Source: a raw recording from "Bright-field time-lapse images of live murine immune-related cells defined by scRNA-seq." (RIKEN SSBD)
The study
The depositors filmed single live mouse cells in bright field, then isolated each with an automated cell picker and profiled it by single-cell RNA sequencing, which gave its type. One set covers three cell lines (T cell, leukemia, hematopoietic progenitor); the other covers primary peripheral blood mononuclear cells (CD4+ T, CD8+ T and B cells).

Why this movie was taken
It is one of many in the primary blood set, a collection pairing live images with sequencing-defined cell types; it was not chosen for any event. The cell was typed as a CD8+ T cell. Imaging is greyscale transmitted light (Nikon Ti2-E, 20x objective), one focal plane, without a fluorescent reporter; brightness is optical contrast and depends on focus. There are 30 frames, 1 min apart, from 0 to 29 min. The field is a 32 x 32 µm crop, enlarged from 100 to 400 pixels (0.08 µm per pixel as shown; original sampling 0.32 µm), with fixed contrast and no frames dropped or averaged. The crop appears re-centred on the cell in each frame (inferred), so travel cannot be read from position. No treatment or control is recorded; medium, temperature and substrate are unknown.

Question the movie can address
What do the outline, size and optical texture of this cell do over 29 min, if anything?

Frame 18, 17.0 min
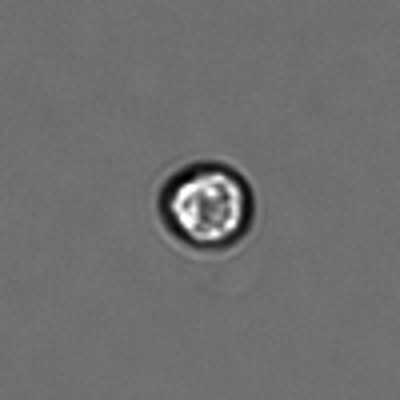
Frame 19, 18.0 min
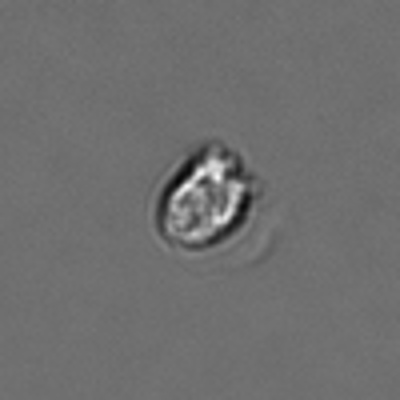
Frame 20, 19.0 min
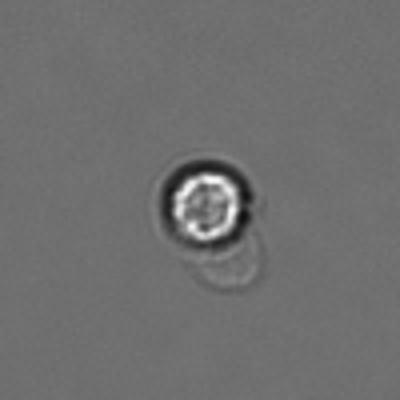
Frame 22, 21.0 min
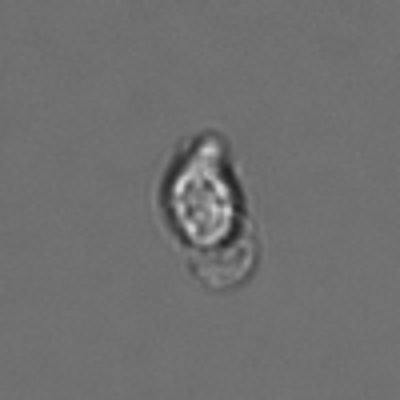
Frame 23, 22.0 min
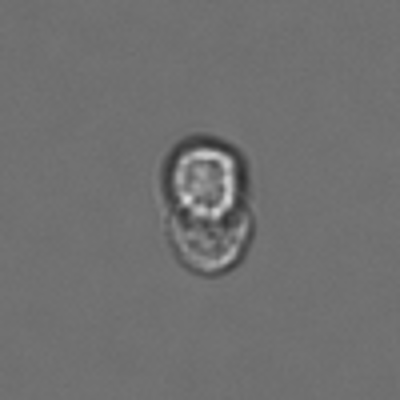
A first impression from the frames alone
A faint sheet appears first and then gains border and texture over about five minutes, far slower than the cell's shape flips. Seen: a barely visible arc at 17 min becomes a smooth dome at 19 min, a broader domain with faint internal texture at 20-21 min, and a mottled, well-bordered lobe at 22 min. The body meanwhile elongates and recompacts from minute to minute. Two time scales therefore coexist in one object. Inference: membrane may spread first as a thin sheet that later thickens and fills with cytoplasm, or a large bleb may rebuild its cortex. Established knowledge: ordinary blebs usually retract within a minute or two, so a lobe that keeps growing for five is atypical. A neighbour slowly coming into focus remains possible.

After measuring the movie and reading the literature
Faint T cell sheet slowly becomes textured lobe
Beside one mouse CD8+ T cell, a barely visible sheet gained a clear edge and grainy texture over about five minutes. This fits a cell spreading a thin skirt and then filling it, but a second cell cannot be ruled out.

What is missing comes first: no data here measure thickness, mass or membrane continuity, so whether the lobe belongs to this cell is inferred.

A CD8+ T cell that had been alternating between round and elongated for 17 minutes shows, at 17 min, a barely visible arc beside it. Over the next five frames the arc becomes a pale dome and then a mottled, bordered lobe. Texture in the exposed lobe rises from 3.3 to 21.6 grey levels between frames 18 and 23, against 1.5-1.9 in matching places on lobe-free frames. The border dip deepens from -3.3 to -32.7, against -2.0 +/- 1.3 in empty background. Frame 18 is marginal. Exposed area only fluctuates between 14 and 22 um2 until frame 24, so 'keeps growing' is too strong, and 'facing travel' cannot be tested in a re-centred crop.

Is it only focus? Body contrast and core-rim polarity fall over the same period, so height or focus does change and probably contributes. But lobe-sized crescents on the edges of whole cells gave a texture as low as the lobe's at frames 18-22 in 0 of 2052 placements over six movies, the sheet appears before the body's contrast falls, and lobe and body share border polarity. The refuter's 'full thickness already at 17 min' is therefore improbable.

Is it a second cell? This is the serious rival. At 23 min the lobe is a round, finely mottled disc with a nearly complete border, overlapping a tailed body, and the body outline has not shrunk. Yet no second outline was visible earlier, and at the end one mottled cell with a pale cap has a footprint of 47-68 um2 (frames 27-30), against 58-61 for the round single cell.

Repeats: 1 of 5 other movies, by eye. plate5_76 (CD8+) goes from pale arc to lobe to two-lobed cell to single oval, without a clean measured rise. plate3_79 domes vanish within 1-2 min. Nothing similar in a third CD8+, a CD4+ and a B cell.

I favour a thin lamella that later thickens as contents enter it (about 58%), over a second cell (32%), focus (5%) or a bleb (5%). Blebs in Arp3-depleted CD8+ cells last tens of seconds; lamellipodia lasting many minutes and maturing into lamella are known, so five minutes is not in itself surprising. The record is silent and no paper was found. Quantitative phase imaging, or a membrane dye in a z-stack every few seconds, would decide.

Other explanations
A second cell arriving or emerging (about 32%). For: two overlapping closed outlines at frames 24 and 26; body area undiminished; lobe texture at frames 23-24 as high as a near-focus cell's. Against: no second outline before frame 18, including when the first cell is narrow (frames 6, 17); it would have to be fainter at frames 18-22 than any whole-cell edge sampled (0 of 2052); at the end the footprint is 66-68 um2 at frames 27-29 and 47 at frame 30, against 58-61 for the single round cell (same threshold). The small excess at 27-29 and the pale cap leave an overlapped or flattened second cell possible.

Focus change only (about 5%). For: body contrast falls from about frame 19 and core-rim polarity goes from about 40 to 4, so focus or cell height does change and probably inflates the lobe's gain. Against: onset at frame 18 while body contrast is normal (p99.5 131); shared polarity; no similar end-of-movie change in plate8_72 (shared clock unknown).

Large persistent bleb rebuilding its cortex (about 5%). For: smooth dome. Against: blebs in Arp3-knockdown CTLs expand in about 19 s, retract in about 32 s and are about 3 um wide, and are absent in controls; this sheet is about 6 um wide and starts at very low contrast.

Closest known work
Nearest: PMC7028084 (opened in passages): primary CD8+ CTLs in bright field; controls make lamellipodia at the leading edge, Arp3-knockdown cells make transient balloon-like blebs (19 s expansion, 32 s retraction, about 3 um). Same: CD8+ cells, sheet versus bleb. Differs: cultured effector cells, second-scale imaging, no slow fill of a sheet in the passages read. Left as new: one measured case of a faint sheet gaining border and texture over five minutes in a blood CD8+ cell.

PMC3914813 (opened in passages): model in which lamellipodia last about 30 s to many minutes and a stabilised one takes the lead; cites about 10 min cycles in which lamellipodium evolves into lamella. Same: persistence of minutes is ordinary. Differs: model and non-lymphoid cells.

PMC10562802 (opened in passages): naive T lymphocytes adhere intermittently on ICAM-1 by bright field and IRM. No sheet filling in the passages read.

PMC7463699 (opened in passages): label-free dry-mass mapping in spreading fibroblasts; the method that would test mass transfer.

PMC8253594 and PMC4328143 (not opened, seen): leader-bleb and stable-bleb migration, in melanoma and zebrafish progenitors.

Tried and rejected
Automated faint-domain detector: fooled by halos and near-focus cells; it rises to 10-23 um2 in plate7_2 frames 16-22, where viewing shows a whole low-contrast cell and no lobe. Automatic ring tracing of the frame 24 lobe and the frame 30 cell cut across the objects; those two areas not used. Body outline as a volume test: defocus inflates it, so its constancy speaks against mass loss without excluding it. Integrated brightness not treated as mass. plate5_76 border readings at frames 23-25 contaminated. Direction of travel: not readable.

